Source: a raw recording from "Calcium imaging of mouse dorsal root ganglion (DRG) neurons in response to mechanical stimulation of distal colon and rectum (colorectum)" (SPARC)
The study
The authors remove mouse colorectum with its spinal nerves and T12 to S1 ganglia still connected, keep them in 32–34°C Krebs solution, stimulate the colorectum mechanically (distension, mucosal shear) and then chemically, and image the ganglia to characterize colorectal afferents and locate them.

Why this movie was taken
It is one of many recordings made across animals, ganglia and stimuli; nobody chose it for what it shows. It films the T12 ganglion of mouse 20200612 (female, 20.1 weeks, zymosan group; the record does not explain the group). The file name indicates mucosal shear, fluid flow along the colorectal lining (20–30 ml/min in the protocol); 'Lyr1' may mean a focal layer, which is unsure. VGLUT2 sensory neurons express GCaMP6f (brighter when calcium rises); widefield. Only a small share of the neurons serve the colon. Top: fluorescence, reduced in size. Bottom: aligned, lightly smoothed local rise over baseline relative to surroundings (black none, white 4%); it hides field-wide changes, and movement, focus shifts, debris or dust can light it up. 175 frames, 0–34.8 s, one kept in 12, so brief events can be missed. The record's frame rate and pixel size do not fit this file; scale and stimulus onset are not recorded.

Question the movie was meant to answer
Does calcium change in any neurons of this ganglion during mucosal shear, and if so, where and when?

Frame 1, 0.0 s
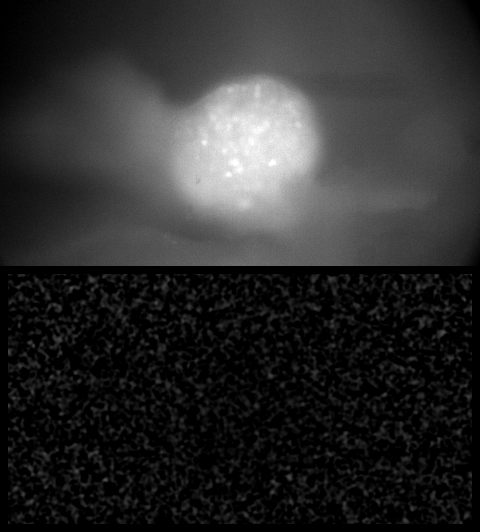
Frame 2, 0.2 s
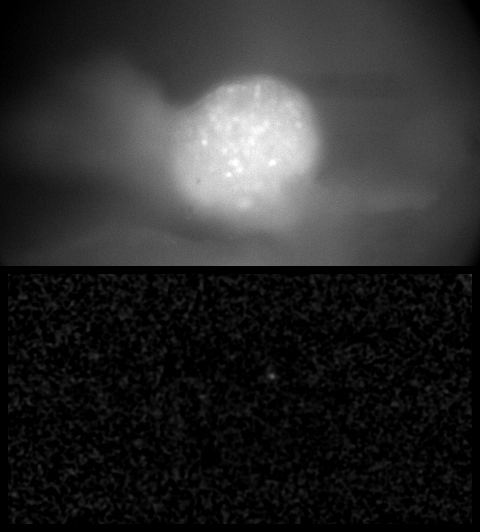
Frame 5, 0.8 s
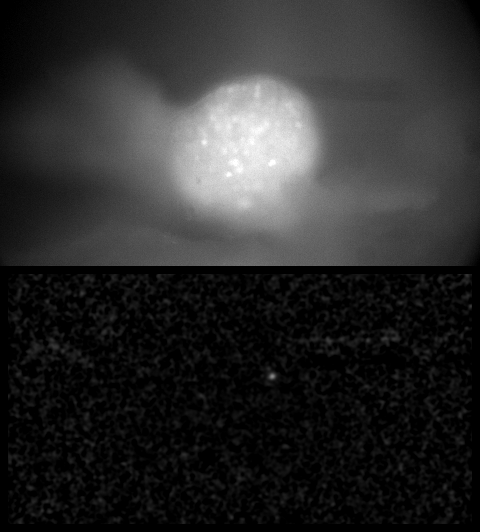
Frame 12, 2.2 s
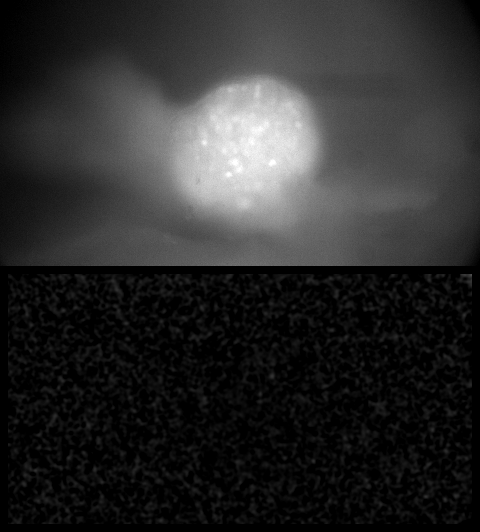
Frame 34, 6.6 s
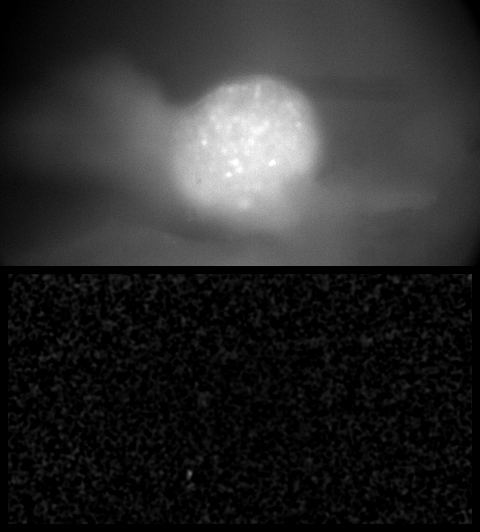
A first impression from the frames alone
One neuron fires two bursts about 31 s apart while nearly all others stay silent. Frames show a compact, fixed, rounded rise already under way at the start (about 2% by 0.6-0.8 s, near the grain by 2.2 s), then silence, then a larger rise from about 31.0 s that peaks near 3.4% around 32.2 s. Recurrence in exactly the same soma makes movement or debris unlikely. Slow climbs with plateaus imply repeated spikes (established GCaMP6f behaviour). According to the notes, this soma also fired near 1 s and 31.5 s in one distension recording and once in two others, which would allow a cycle of about 30 s. A primary afferent soma that bursts on a slow clock without following the stimulus would be unusual. It could be an intrinsic burster, ectopic firing after zymosan or dissection, or input from a slow gut-wall rhythm. Two bursts cannot establish a period.

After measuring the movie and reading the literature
One sensory neuron bursts without following gut stimuli
In one mouse sensory ganglion still connected to the gut, what appears to be one nerve cell gave six brief calcium bursts in four short recordings, three of them while the gut was apparently not being stimulated, but the recordings are too short to show that it keeps a regular clock.

What cannot be shown comes first: no stimulus log, no recording without stimulation, no nerve block and no minutes-long trace exist here, so neither spontaneity nor rhythm can be proven. All counts come from one ganglion of one mouse.

A T12 ganglion holds many sensory neurons, few serving the colon. In this recording during mucosal flow, one soma brightens twice and is otherwise quiet. The brightening is real: 2.9% and 4.4%, against 0.37% noise per frame and at most 1.0% at random positions. It is compact, returns to within 0.2 pixel, and appears in the unprocessed panel, so display processing did not make it. A second soma fires at about 18 s, so the cell is not quite alone.

The first reader proposed a neuron on a slow clock that ignores the stimulus. The second half is partly supported. Tissue movement and dust crescents reveal likely stimulus times. A soma at the same place bursts in all four movies of this ganglion, six bursts in all. Three of six fall outside inferred stimulation: two in the main movie, before flow starts and 3.4 s after it ends, and one before the first step of a distension movie. One begins slightly before a slow distension ramp and is ambiguous. Two count against the claim: one begins 1 to 1.5 s after flow starts, another 2.2 s into the strongest distension step. Yet the same step in the other distension movie, and 23 s of flow in the main movie, evoked nothing. No single response rule fits, but some bursts may be evoked.

The clock is unproven. Two movies give intervals of 31.6 and 31.0 s; the other two show one burst each, which does not contradict it. A 35-s window can hold only one such interval, the first burst is cut off, and the idea followed from seeing the data. Random placement would rarely give two such gaps (P about 0.0002), but a long refractory pause would, and a 31-s clock would show two bursts in at least two of four windows only about 7% of the time. Matching absolute times in two movies leave a link to recording start open.

The best reading is intermittent ongoing firing of one sensory neuron. Several spikes per burst, and identity across focal layers, are inferred. Where spikes begin, and whether zymosan matters, is untested.

The source paper, in the parts read, reports evoked responses only. The nearest opened result is spontaneous transients in single ganglion neurons after paw inflammation. What is left as new is one gut-attached example. Its practical point: an ongoing burst in a short recording could be counted as a stimulus response.

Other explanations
1. Slow clock of about 31 s. Probability 0.12. For: peak intervals 31.6 and 31.0 s in 2 of 4 movies; the 2 single-burst movies do not contradict it; random placement gives two gaps of at least 30.6 s with P about 0.0002. Against: post hoc, in a cell picked because it drew the eye; a long refractory pause gives the same; no window can hold a second interval; at least two of four windows would show two bursts with P only 0.07 under a 31.2-s period.

2. Tied to recording start, light or a protocol event. Probability 0.10. For: bursts at 0 and about 31 s in 2 of 4 movies (trace r = 0.70). Against: 2 of 4 have nothing at those times; the matching two are different stimuli whose other strong soma differs (17.8 s against 7.4 and 28 s).

3. Unreliable mechanosensory responder, with some bursts evoked. Probability 0.25; can coexist with ongoing firing. For: 2 of 6 bursts fall in stimulation and 1 more is near a step. Against: 3 of 6 do not; strongest step ignored in 1 of 2 distension movies. Late after-effects of earlier stimuli are not excluded.

4. Input from spontaneous gut-wall contraction. Untested; wall not filmed. No ganglion displacement step precedes the main movie's bursts.

5. Movement, dust or focus. Below 0.02. Dust crescents are real in the distension movies and follow the steps; this compact spot does not.

6. Two stacked neurons, one per layer. Probability 0.10. For: spot wider in layer 2 (6.4-8.7 against 5.2-5.3 px), offset 1-2 px. Defocus explains this too. If true, only 3 bursts in 2 movies belong to the layer 1 cell.

Probabilities overlap and do not sum to 1.

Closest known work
Nearest: PMC11017743 (passages read): spontaneous GCaMP6s transients in mouse lumbar ganglion after paw inflammation, silenced by lidocaine on the nerve. Same: ongoing firing of single sensory neurons imaged in the ganglion. Differs: in vivo, skin, no gut. Left as new: one example in a T12 ganglion attached to colorectum, without proof of origin.

PMC9522796 (passages read): ex vivo trigeminal ganglion; in adults under 2% of neurons fire spontaneously; no oscillatory pattern seen at younger stages. Same: sparse ex vivo firing. Differs: other ganglion, no end organ.

PMC12140901 (passages read): sporadic clustered firing after nerve injury, linked to vessel movement. Differs: groups of adjacent neurons.

PMC6513768 (Methods, Results read; no match for spontaneous/ongoing): same laboratory's colorectum-DRG imaging; evoked responses.

PMC3791392 (passages read): stretch-evoked transients in colon afferent endings with contraction blocked; not slow bursts.

PMC3081829 (not opened, listing only): spontaneous activity and oscillations in injured DRG neurons of rats.

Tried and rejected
Movement, focus, bleaching, saturation, duplicate frames: rejected as causes. One acquisition under two file names, or simultaneous dual-plane recording: rejected, since other somata and tissue movement differ. One fixed response rule to flow or distension: not supported by 6 bursts. Changed on rechecking: step times in distension layer 2, missed by whole-ganglion movement, were recovered from dust crescents and put one burst inside the strongest step, which weakened the claim. A burst-to-contraction link could not be tested. The random-placement calculation is post hoc and is not proof of rhythm.

